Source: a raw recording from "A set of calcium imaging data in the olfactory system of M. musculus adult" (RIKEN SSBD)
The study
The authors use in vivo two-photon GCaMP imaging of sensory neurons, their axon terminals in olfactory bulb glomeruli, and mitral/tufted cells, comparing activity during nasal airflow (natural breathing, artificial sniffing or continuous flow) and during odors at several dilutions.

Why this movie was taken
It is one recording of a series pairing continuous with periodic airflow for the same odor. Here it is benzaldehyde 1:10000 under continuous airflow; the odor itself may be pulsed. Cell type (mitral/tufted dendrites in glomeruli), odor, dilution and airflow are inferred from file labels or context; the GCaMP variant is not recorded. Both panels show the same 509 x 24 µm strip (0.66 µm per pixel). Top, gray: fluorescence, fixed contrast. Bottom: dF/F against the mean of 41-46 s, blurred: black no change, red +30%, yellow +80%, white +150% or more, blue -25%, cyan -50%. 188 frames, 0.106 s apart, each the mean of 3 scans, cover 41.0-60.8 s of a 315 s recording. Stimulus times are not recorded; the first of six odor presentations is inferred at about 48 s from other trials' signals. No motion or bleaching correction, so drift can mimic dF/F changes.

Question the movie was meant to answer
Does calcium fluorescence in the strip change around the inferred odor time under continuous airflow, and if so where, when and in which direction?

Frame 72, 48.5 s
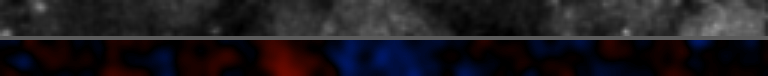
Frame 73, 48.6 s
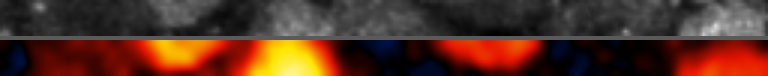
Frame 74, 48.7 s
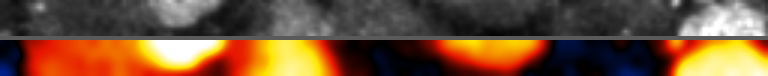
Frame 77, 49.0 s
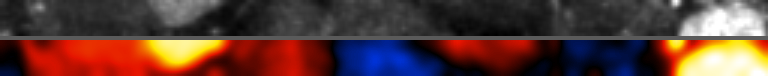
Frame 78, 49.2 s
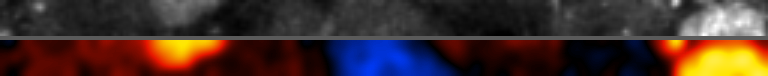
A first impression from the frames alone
Two shared calcium volleys about 0.75 s apart under continuous airflow, with no third. Seen: glomeruli far apart rise together at 48.6 s (frame 73), fall, and rise together again at 49.4 s (frame 80). The leader returns to baseline between them. No shared rise appears near 50.1-50.2 s, where a third would be due. Known: mitral/tufted activity normally follows sniffing, which imposed continuous flow should weaken. Inference: residual respiration, pulsed odor delivery or a circuit rhythm could pace the volleys. My earlier notes put the paired periodic-airflow volleys about 0.65 s apart, close to the 0.6 s sniff, so the longer interval here may be set differently. The abrupt stop after two cycles is also unexplained.

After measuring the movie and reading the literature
Two shared responses to probably pulsed odor
In one trial with steady airflow, all five measured odor-responding regions in a strip of mouse olfactory bulb lit up together twice, about 0.73 s apart, and one trial with rhythmic airflow also gave two large responses, about 0.63 s apart; odor delivery probably set the number, but no delivery record exists to test that.

Mitral and tufted cells normally fire in step with sniffing, so paired volleys in a steady air stream look surprising. What drives them is untested: there is no odor trace, breathing record, steady-odor trial or second continuous-airflow trial.

The pair itself is real. In one presentation, 5 of 5 responding regions rise at about 48.6 s, fall, and rise again at about 49.4 s, each time by at least 22 baseline SD, while the mid-strip and a non-responding region do not rise. The interval is 0.73 s over 88 blocks. Only two regions reset fully in the gap. No third shared volley follows: a test that detects an injected third volley of 5-10% of the first finds none, although three places begin slow rises at about 50.1-50.3 s. Averaging, display clipping and lateral drift cannot create two volleys.

The one comparison movie, under periodic airflow, also shows two large volleys in the same five regions, starting within about 0.04 s of the same file time. This suggests that the stop after two marks the end of odor delivery. The caution is that my shared-rise test is weak there and misses even a 30% third volley. The periodic volleys fall close to the sniff cadence in three regions and 0.08-0.12 s early in two.

Before odor, continuous airflow leaves no rhythm shared by the regions: 0 of 8 have a significant spectral peak, against 7 of 8 showing the sniff in the periodic movie. This agrees with rats, in which clean continuous nasal airflow never induced a slow bulb rhythm (PMC3027679). It is not perfectly quiet. The brightest region fluctuates weakly at 1.28 Hz, near the volley interval, but its extrapolated peaks miss the volleys; another region shows 1.56 Hz later. Residual flow or breathing stays possible.

I favor two odor pulses, at about 60%. Mouse output cells are known to follow odor pulses (PMC9145232). The main evidence against simple 0.60 s pulses is timing: 78 of 78 matched blocks have a longer interval than in the periodic trial, by a median of 0.09 s, because the first volley is earlier and the second later. Sampling error is about 0.02 s, but these are single trials. The matching block order in both volleys (r 0.91) fits shared input but also a circuit rhythm, so that remains open at about 15%.

The source is probably Iwata, Kiyonari and Imai 2017 (cited), which I could not read; the file label suggests that its Figures 7 and S7 use these recordings. The observation stands; its cause is undecided but probably ordinary.

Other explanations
1. Odor-triggered circuit rhythm (burst, inhibition, second burst, stop): about 15%. For: interval longer than the sniff, two regions reset fully, undershoot after volley 2, slow regional waves later. Against: volley 2 is larger than volley 1 in 2 of 5 regions and then stops abruptly; two large volleys also under sniffing. Not tested.
2. Residual breathing or imperfectly steady flow modulating an odor plateau: about 15%. For: the brightest region fluctuates before odor at 1.28 Hz (R2 0.26; 1.30 and 1.20 Hz in the two halves), a period near the interval; the 'between' region shows 1.56 Hz after odor (p 0.007, one of 16 tests; 1.56 and 1.60 Hz in the two halves). Against: 1 of 8 regions before odor, overall p 0.20, with the p <1/150 in a band chosen after the fact; extrapolated peaks at 48.52 and 49.30 s miss that region's volley peaks near 48.95 and 49.5 s, though the extrapolation is imprecise. No breathing trace.
3. Onset plus offset response: about 5%. Same block order in both volleys (r 0.91) argues against it.
4. Motion, focus or lamp artefact as cause of the volleys: under 2%. Axial focus was not measured directly.
5. Interval difference between movies is sampling error: under 5% (simulated error about 0.02 s). Ordinary trial-to-trial variation or sniff/delivery timing is quite possible: one trial of each.

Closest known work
Nearest opened: PMC9145232. Mouse mitral/tufted cells follow odor pulses at 2-20 Hz with delivered airflow held constant. Same: output cells following odor pulses. Differs: freely breathing, electrophysiology, known valve times. Left as new here: only the 0.73 s against 0.63 s interval, from one trial each.
PMC3027679 (opened): in cannulated rats, continuous clean nasal airflow never induced a slow LFP rhythm. Same: airflow uncoupled from breathing, no ongoing slow rhythm. Differs: rat, LFP and units, continuous flow tested without odor.
PMC3610170 (opened): one discrete mitral/tufted calcium response per inhalation in anesthetized mice. Differs: natural breathing.
PMC7378796 (opened): sniff-locking in GCaMP6f signals; cites Iwata 2017. No steady-flow condition in passages read.
PMC8059884 (opened): glutamate input under artificial inhalation with glomerulus-specific latencies; cites Iwata 2017. Different sensor.
PMC8127944 (not opened, abstract opening only): plume dynamics structure mitral/tufted activity.

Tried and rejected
- Shared rhythm before odor in the continuous movie: none in 0 of 8 regions by full-spectrum test; positive control 7 of 8 in the periodic movie. Exceptions reported: 1.28 Hz in the brightest region, 1.56 Hz later in 'between', and one pair of regions correlated at 0.35.
- The 1.28 Hz fluctuation as pacemaker: its extrapolated peaks miss the volleys.
- Third volley: absent in the continuous movie with sensitivity of 5-10% of volley 1; the same test is insensitive in the periodic movie, missing 30%.
- Periodic volleys on the sniff cadence: predicted minus observed half-rise for volley 1 is left 0.02, lead 0.05, between 0.06, round 0.11, brightest 0.12 s; for volley 2 0.00, -0.02, 0.01, 0.08, 0.09 s. Close in three regions, 0.08-0.12 s early in two, so only approximately on cadence.
- Data processing: averaging three scans to 0.106 s could hide faster events but cannot create two volleys; simulated timing error is about 0.02 s. Display clipping flattens brightest-region peaks only. Light blur mixes neighboring pixels, not distant regions. Excerpting one of six presentations prevents a replication count. Lateral motion and repeated frames checked.
- Six-presentation average, other continuous trials, respiration, odor trace: not available.

